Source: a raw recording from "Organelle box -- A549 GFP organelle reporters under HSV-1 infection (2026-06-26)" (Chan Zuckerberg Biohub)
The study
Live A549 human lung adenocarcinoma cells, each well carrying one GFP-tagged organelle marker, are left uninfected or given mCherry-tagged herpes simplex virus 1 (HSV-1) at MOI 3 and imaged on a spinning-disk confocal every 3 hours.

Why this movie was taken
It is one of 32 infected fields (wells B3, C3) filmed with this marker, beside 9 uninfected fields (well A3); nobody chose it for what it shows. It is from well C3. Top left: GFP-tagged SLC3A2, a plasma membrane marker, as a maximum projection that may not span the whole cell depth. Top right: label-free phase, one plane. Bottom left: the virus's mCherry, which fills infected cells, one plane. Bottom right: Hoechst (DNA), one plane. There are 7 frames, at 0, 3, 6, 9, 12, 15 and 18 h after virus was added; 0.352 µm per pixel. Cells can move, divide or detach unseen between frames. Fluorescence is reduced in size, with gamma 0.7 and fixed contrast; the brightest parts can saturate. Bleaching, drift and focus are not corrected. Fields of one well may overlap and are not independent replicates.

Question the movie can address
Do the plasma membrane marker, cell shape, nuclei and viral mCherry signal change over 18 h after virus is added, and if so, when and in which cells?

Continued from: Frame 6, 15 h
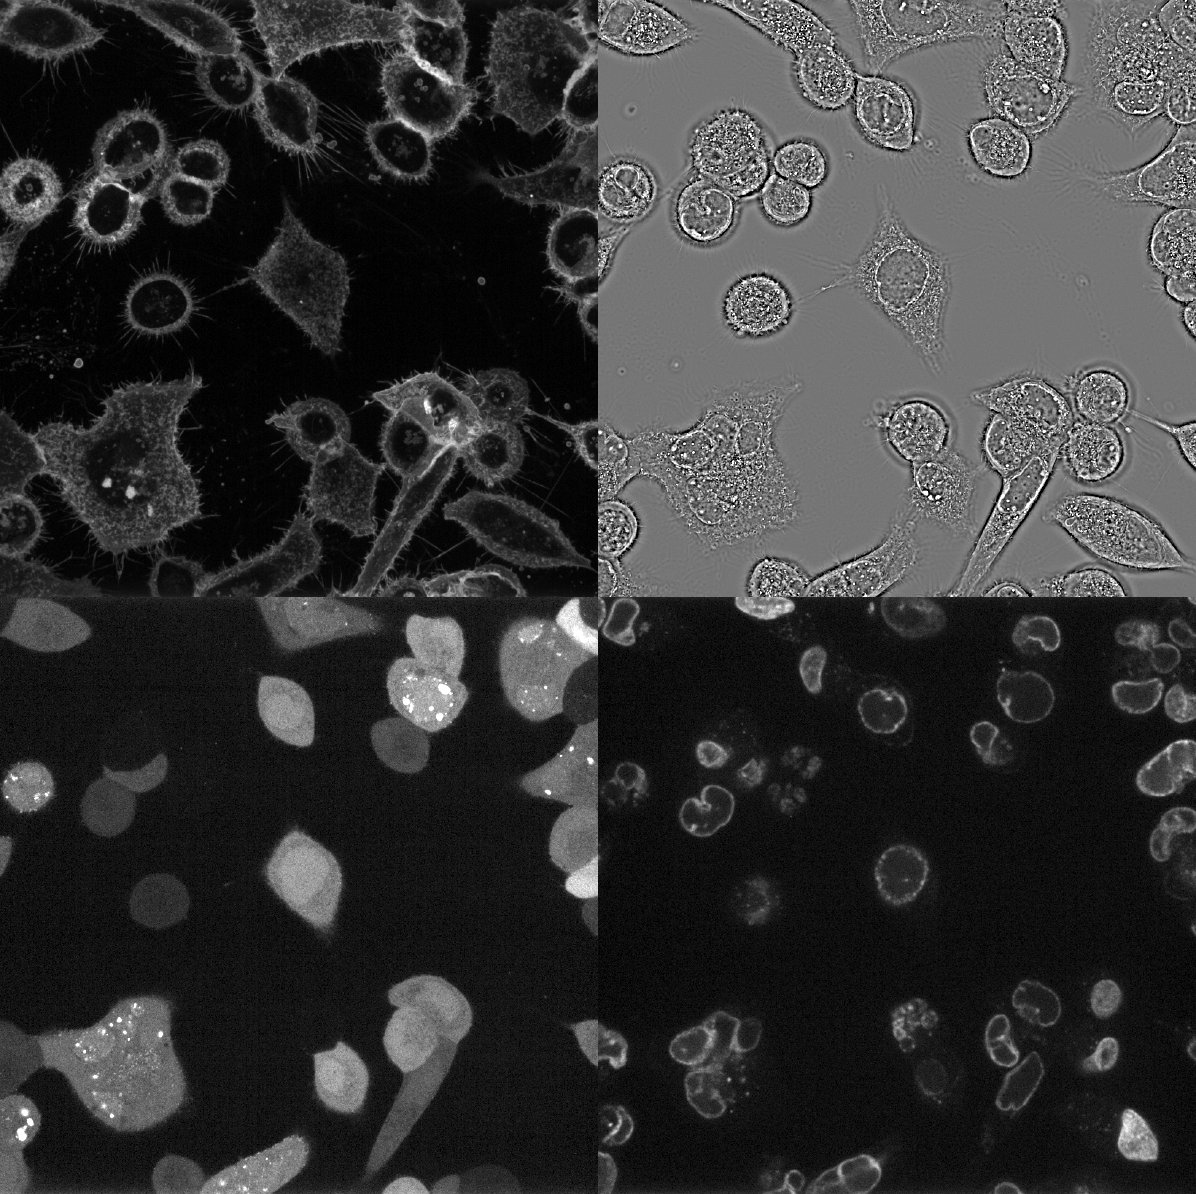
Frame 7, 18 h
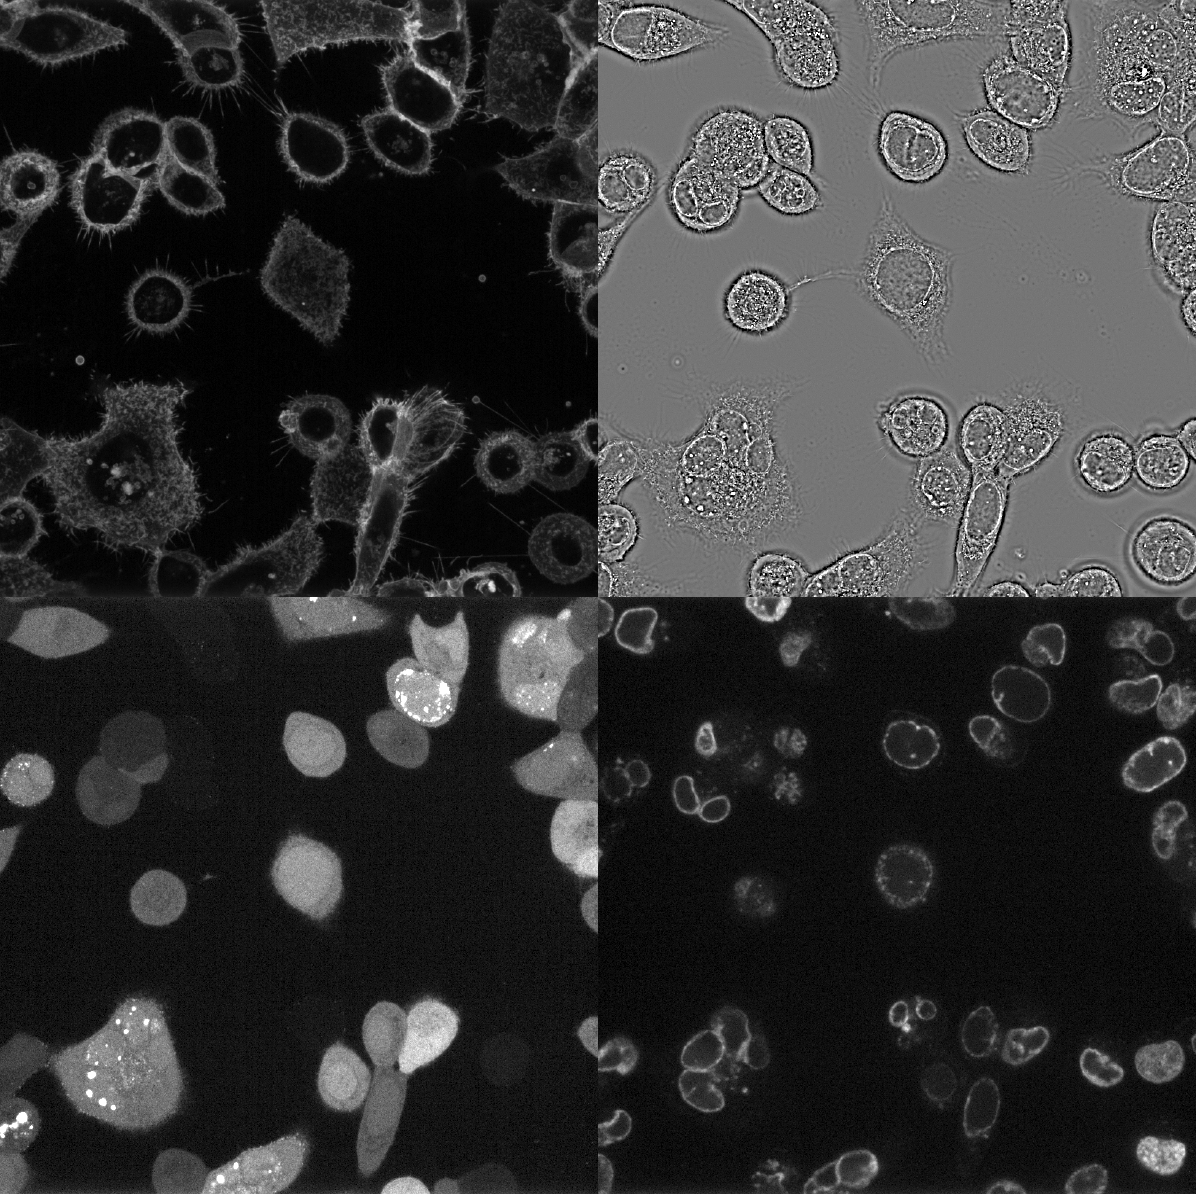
Infection keeps advancing mainly through late-starting A549 cells, and none in view has visibly lysed. The large rounded cell in the upper-left cluster has turned clearly mCherry-positive, and the central cell's tethered partner has brightened, again showing contraction before detectable reporter. The central cell itself has not brightened since 12 h, suggesting a plateau. Contraction still lacks a single cause: the spindle-shaped cell at lower right has apparently rounded while remaining mCherry-negative, its nucleus still filled with chromatin.

In the lower cluster, the cap-shaped cell has shifted aside, its SLC3A2-lined membrane drawn into fibres, and is now clearly brighter than its round neighbour. Cytoplasmic mixing, suggested at 15 h, is therefore unlikely there. The flat lower-left cell still shares even mCherry around several hollow nuclei, so fusion remains probable.

In one upper cell the bright mCherry bodies near the nuclear margin have multiplied along it, suggesting assembly or aggregation in or over the nucleus. The two small upper-left cells keep clumped Hoechst and now carry very faint mCherry, favouring fragmented or multilobed nuclei in infected cells over ongoing mitosis.

SLC3A2 still outlines contracted and spread cells but has dimmed; the central spread cell has lost nearly half of its projected signal since 9 h, so infection is accompanied by a fall in detectable surface marker.

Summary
HSV-1 uses the A549 nucleus to replicate its DNA while viral proteins reshape the surface and cytoskeleton. At 0 h the cells formed a nearly confluent sheet with chromatin-filled nuclei. By 3 h a subset had contracted, leaving SLC3A2-lined retraction fibres, before any mCherry was detectable. At 6 h about eight cells were faintly positive, and most of these had hollow nuclei with Hoechst at the rim, as expected when replication compartments push chromatin outward (PMC6832731). Positive cells roughly doubled by 9 h, and about five in six nuclei lay in positive cells by 18 h; the central early cell levelled off after 12 h while late starters rose. The central cell contracted, then re-spread by 9 h as its lobed nucleus began to swell toward a sphere. The flat lower-left cell probably fused with one neighbour by 9 h and another by 15 h. SLC3A2 dimmed throughout. A few rounded cells stayed mCherry-negative. No cell visibly lysed, although unseen detachment cannot be excluded.

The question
Yes, all four change. Cell shape changes by 3 h in a subset and widely by 6 h, in cells that later express mCherry and in some that never visibly do. SLC3A2-covered area fell from 90% to 42% of the field, whereas two uninfected fields expanded from about 63% to near-complete cover. Viral mCherry appears at 6 h, at different times in different cells, and never in those uninfected fields. Nuclei hollow from 6 h, mainly but not only in mCherry-positive cells; uninfected nuclei almost never do. SLC3A2 gains retraction fibres and bright bodies, loses two seams and becomes dimmer: its median level within cells about halved here and fell 43-48% in two other infected fields, but rose about a quarter in the uninfected ones. Rounding exaggerates this, yet a spread cell dimmed too, and bleaching alone would dim uninfected cells. Host shutoff by HSV-1 (PMC7925104) or internalisation could contribute. Viral cause is strongest for the hollow nuclei. Early contraction goes with the infected wells, but a reaction to the inoculum cannot be separated.

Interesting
1. Probable syncytium. The lower-left cell lost one SLC3A2 border between 6 and 9 h and a second between 12 and 15 h, each time sharing even mCherry and adding a hollow nucleus. Bright SLC3A2 bodies nearby may be internalised boundary membrane. I am fairly sure. Mixed cells carrying different cytoplasmic dyes, with or without gB-blocking antibody, imaged every few minutes, would test it.

2. Nuclear mCherry bodies. Fine puncta within the nuclear outline of one upper cell at 6 h became a few large bodies near its Hoechst rim by 9 h and had multiplied along it by 18 h. They could be capsid-related assemblies or reporter aggregates; some tagged VP26 capsid proteins aggregate in nuclei (PMC3432071), but this virus's tag is not described. Growth is clear; nuclear location is likely and identity unknown. Confocal stacks with capsid and ICP8 staining would help.

3. Fragmented nuclei in late or weak expressers. The rounded lower-cluster cell had clumped Hoechst at 12 and 15 h and small separate rings at 18 h; two small upper-left cells, apparently from one division, kept clumps. All had only very faint mCherry by 18 h. Failed mitosis with micronucleation, or apoptosis, could explain this. Confidence is low. Lamin, tubulin and cleaved-caspase staining, compared with uninfected wells, would distinguish them.

